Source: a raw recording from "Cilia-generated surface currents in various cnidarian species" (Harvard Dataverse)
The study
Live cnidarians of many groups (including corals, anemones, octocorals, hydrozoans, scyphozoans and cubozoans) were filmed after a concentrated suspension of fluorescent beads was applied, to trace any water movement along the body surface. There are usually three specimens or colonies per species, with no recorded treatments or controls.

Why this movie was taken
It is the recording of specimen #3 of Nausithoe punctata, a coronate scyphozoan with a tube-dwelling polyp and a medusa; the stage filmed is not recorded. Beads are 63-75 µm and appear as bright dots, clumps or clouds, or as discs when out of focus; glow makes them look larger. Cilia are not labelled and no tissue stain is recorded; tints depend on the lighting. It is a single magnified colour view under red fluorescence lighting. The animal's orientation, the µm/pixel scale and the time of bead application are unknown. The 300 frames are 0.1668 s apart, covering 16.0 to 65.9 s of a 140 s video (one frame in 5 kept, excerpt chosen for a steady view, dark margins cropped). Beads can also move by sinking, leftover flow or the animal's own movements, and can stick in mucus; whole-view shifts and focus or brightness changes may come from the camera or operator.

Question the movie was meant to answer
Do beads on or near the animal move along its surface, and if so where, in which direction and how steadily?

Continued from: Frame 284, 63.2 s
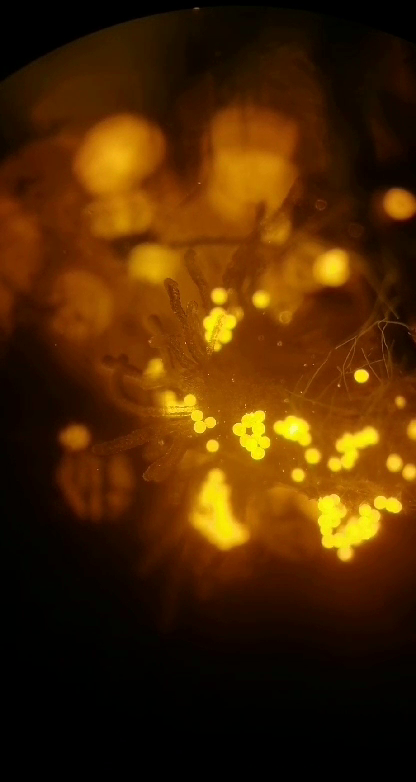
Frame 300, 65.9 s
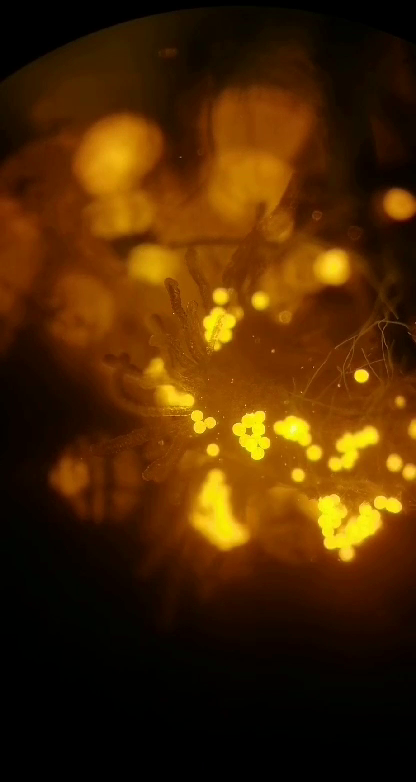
The polyp keeps its crown expanded without grasping, but the outermost open-water process probably tilts in depth: its outer half blurs while its tip position barely changes and the trio stays sharp. Slow muscle relaxation or passive swaying could do this; a small focus shift cannot be excluded.

The tracked bead shifts outward by only about 0.2 diameters and blurs into the four-bead group, whose lower beads become more hidden behind the crossing process. The group is probably still rolling or lifting on tissue or mucus. The first candidate's neighbour slips about 0.3 diameters farther from the row, while the first candidate and the trio hold. The bead between the lower clumps has practically stopped close to the row, although specks still approach the row from its side; contact or slower water near the surface could hold it there.

The single outside bead passes the outermost tip without sticking. It accelerates from about 0.8 to 1.3 diameters per second, veers away from the crown and blurs strongly. Circulating water plus sinking explains this better than a feeding current, since nothing draws it inward.

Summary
The animal is probably a Nausithoe polyp with its tentacle crown open. Coronate tentacles usually catch prey with nematocysts and bend by muscle; here no tentacle grasped a bead in 50 s. Instead the crown slowly opened. The outermost process swung through roughly 30 degrees from the start and lengthened after about 45 s, a folded tip pushed outward, and an upper tentacle's tip moved more than one bead diameter. Slow muscle relaxation or swaying could do this. Beads farthest from the tentacles probably lie on the tube or column behind the crown.

Most beads rested, probably held by contact or mucus, while water moved past them. By 22.2 s one bead had travelled nearly three diameters against the general drift and stopped at the row of beads. From 22 to 32 s another was carried in among the tentacles, where it slowed and crept without clear capture. Between about 52 and 66 s outside beads moved in opposing directions, so the water probably circulated, and a second bead rose toward the row and stopped near it.

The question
Yes: particles move close to the animal, in a consistent pattern. Tiny specks converge on the row of beads from both sides throughout the movie. From the upper tentacles they move with the drift at about 0.6 bead diameters per second, falling to 0.2-0.3; from the lower clumps they move against it at about 0.2-0.5. They slow as they near the row. The two large beads that rose to the row, each by roughly three diameters, follow the same stream. Sinking or a one-way leftover current would not make both sides converge. Ciliary pumping could, but so could convection around a body warmed by the lamp, or an eddy, so ciliary transport is unproven. Two resting beads between the row and the tentacles also crept outward by about 1.3-1.5 diameters, perhaps with moving tissue. Large beads held by mucus or contact under-report the flow.

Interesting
1. The converging stream persists for 50 s although the drift above the tentacles weakens from about 2.2 to 1.2 diameters per second. I am confident of the convergence, unsure of the driver. Compare a live polyp, one with cilia blocked and an empty tube, under dim and bright light: only ciliary flow should need working cilia, and only convection should follow the lamp.

2. The tentacles spread outward while beads near their bases crept the same way and beads farther back did not. Extending tissue may therefore carry resting beads. Confidence is moderate. Track tissue landmarks and labelled mucus together, with muscle relaxed, to separate stretch from mucus flow. The absence of grasping could mean the polyp ignores objects without prey chemistry; extract-coated beads would test that.

3. One bead beside the fine threads near the crown stayed put from 16.0 to 65.9 s while water moved around it. If the threads are algae or another epibiont, they might trap particles and shelter the polyp's surface. Confidence is low, because contact is unproven. Identify the threads by microscopy or sequencing, then compare bead retention before and after removing them.

